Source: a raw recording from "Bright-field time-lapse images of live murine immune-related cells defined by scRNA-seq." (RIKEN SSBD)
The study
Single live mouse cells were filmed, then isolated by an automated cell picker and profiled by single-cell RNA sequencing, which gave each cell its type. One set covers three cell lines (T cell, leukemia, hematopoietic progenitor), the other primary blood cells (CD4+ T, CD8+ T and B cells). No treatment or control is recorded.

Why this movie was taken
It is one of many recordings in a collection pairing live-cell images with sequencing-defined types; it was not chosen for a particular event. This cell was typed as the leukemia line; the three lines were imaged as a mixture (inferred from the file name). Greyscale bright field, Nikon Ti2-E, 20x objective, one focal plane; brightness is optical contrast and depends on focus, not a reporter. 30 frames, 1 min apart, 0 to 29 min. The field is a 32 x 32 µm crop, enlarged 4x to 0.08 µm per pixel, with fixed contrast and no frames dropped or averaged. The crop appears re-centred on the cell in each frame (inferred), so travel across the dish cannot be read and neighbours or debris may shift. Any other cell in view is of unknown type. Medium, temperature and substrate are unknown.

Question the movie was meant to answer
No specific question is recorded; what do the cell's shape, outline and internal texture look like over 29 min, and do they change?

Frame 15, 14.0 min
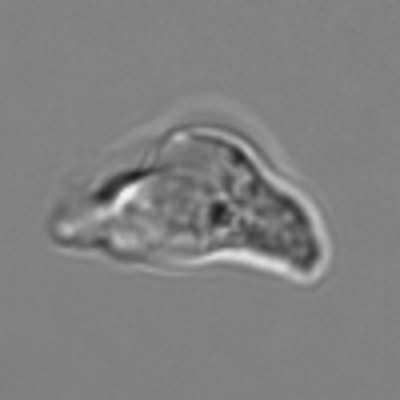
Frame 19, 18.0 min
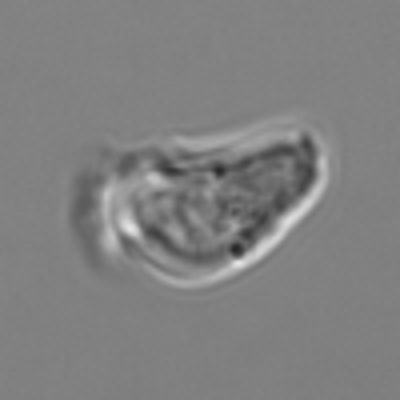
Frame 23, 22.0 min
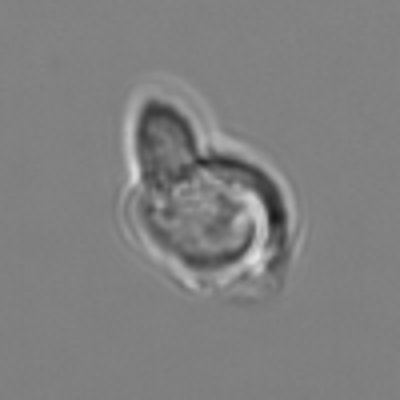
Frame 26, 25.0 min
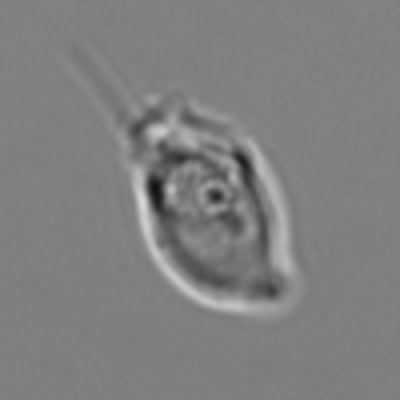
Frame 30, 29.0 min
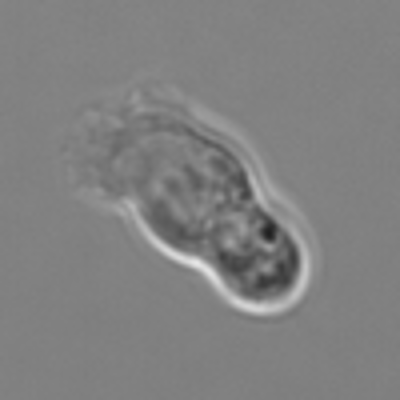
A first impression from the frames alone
The new front may grow along, or by re-inflating, the cell's own retraction fibre. Frames: a faint line appears at 24 min and becomes a straight process at least 8 µm long at 25 min. At 26 min a spindle-shaped swelling on a narrow stalk lies close to it, and at 27 min a granular lobe covers that track, joined to the body by a narrow neck. The swelling begins as a spindle on a stalk, not a flat sheet. Knowledge: retraction fibres are membrane tubes that stay attached to the substrate, and some cells respread along them. Inference: the fibre could have acted as a ready-made adhesive path or as a tube that cytoplasm re-entered, giving the cell a short memory of where it had been. The second, pale protrusion beside it at 26 min shows that growth was not confined to the fibre.

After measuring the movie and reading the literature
A crawling cell reverses along its tail track
One mouse leukemia cell left a thin thread behind its tail, then turned round and crawled back over the same line, but the outer half of the thread had already faded from view before the new front grew there, so whether the thread guided it is untested.

One event in one cell is described; 0 of 5 other movies repeat it. The decisive tests, cutting the fibre and filming a membrane dye faster, cannot be run here. The one available test, whether the outer thread was still visible when the new front advanced, came out against a continuous guide.

This leukemia cell crawls fast and its crop follows it, so raw frames cannot say whether a later protrusion sits where an earlier thread lay. The faint background pattern can: one-minute shifts agreed with 17 of 18 longer intervals, while frames matched to another movie gave no clear peak. Whether the pattern belongs to dish or camera is unknown; if camera, stage error enters.

At 23 min the cell heads down and right with a broad tail. At 24 and 25 min a straight thread, finally 7.4 um long, stays put to within 0.16 um sideways on the ground the tail had occupied, while the body moves on. That is how a retraction fibre stuck to the substrate behaves, though no marker shows it.

At 26 min the outer half has lost at least about 85% of its contrast. The detector finds the same thread pasted in at 20% strength, but a remnant near 10%, or one lifted out of focus, would escape, and the value nearest the spindle is slightly negative. A spindle on a stalk lies on the inner part of the line. One minute later a granular lobe, parallel to the thread within 0.9 degrees, reaches the old tip position; then the cell retraces its path, 16 um out and 18 um back.

The simplest account is that the tail stub, after losing its fibre, refilled and became the front. Against the fibre as cause: tail, thread and body were already aligned, a second protrusion pointed 42 degrees away, and an earlier turn showed no thread. The lobe's full overlap with the earlier footprint is weak evidence, since it stays above 0.9 when turned 10 degrees. For the fibre: the lobe stops within 0.1 um of the last thread point.

Re-centred cropping alone would have misplaced the structures by micrometres, hence the registration; enlargement smooths detail below 0.32 um. No frames were averaged or dropped (record), and neither step would create an 8-grey-level thread in two frames.

Cells returning over their own footprints are known (PMC8257581), as is respreading along retraction fibres after mitosis (PMC7614879). What is left is a minute-scale sequence in one amoeboid cell. The dataset record mentions none of it.

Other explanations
1. Growth along, or re-inflation of, the thread (first reader): about 20% in all; 15% for the version where the fibre itself sets the new direction. For: coaxial to 0.9 deg; spindle-on-stalk first; lobe edge near the old tip. Against: outer thread largely undetectable at 26 min, with a detector that finds it at 20% contrast. Re-inflation of the inner part, or a thread out of focus, stays open.
2. Independent protrusion sharing the axis because tail, thread and body were already collinear: about 15%. For: a second protrusion 42 deg away at 26 min; an earlier turn without a visible thread. Against: spindle only 0.14 um off the axis. One event gives no statistics.
3. Adhesive or chemical footprint, with no role for the fibre: compatible with the overlap (1.0) and not separable from the best explanation; overlap stays above 0.9 at 10 deg off.
4. Another cell, splice or crop artefact: under 5%. Registration is continuous (26->27 min z 21.9); the lobe is joined by a neck and no separate cell is in view at 26 or 28 min.

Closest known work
Nearest: PMC8257581 (opened, passages read): crawling cells leave footprints on micropatterns and reverse within their visited area. Same: return over own path. Differs: hours-long deposited footprint; no fibre re-entry in passages read.
PMC7614879 (opened, passages read): daughter cells respread along retraction fibres to the mother's footprint. Same: fibres mark former shape and guide respreading. Differs: after mitosis, persistent fibres, epithelial cells.
PMC10165398 (opened, passages read): in HeLa cells detached with Accutase, retraction fibre adhesions slip, whereas mitotic tips hold. Same: weak interphase anchoring. Differs: enzyme treatment, no reversal.
PMC7617726, PMC9786993, PMC12887596 (not opened; abstracts): migrasome swellings on retraction fibres; not a cell-connected lobe.
Left as new: only the minute-scale sequence (thread, loss of its outer part, coaxial spindle, lobe, reversal) in one amoeboid leukemia cell; its causal meaning is not shown. The literature search was limited and its last query did not run.

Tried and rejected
Raw crop positions: rejected, since crops shift 2-13 um per minute here. First masking gave a wrong 28->29 peak (frame pair 28->29); corrected in a check and confirmed by longer pairs in a check. A 30-frame least-squares solution left early positions implausible and is not used. High gain saturated and hid the thread. A line search of the 26 min upper field returned only the spindle edge. Full footprint overlap was considered as evidence for the thread and downgraded after the rotation null.

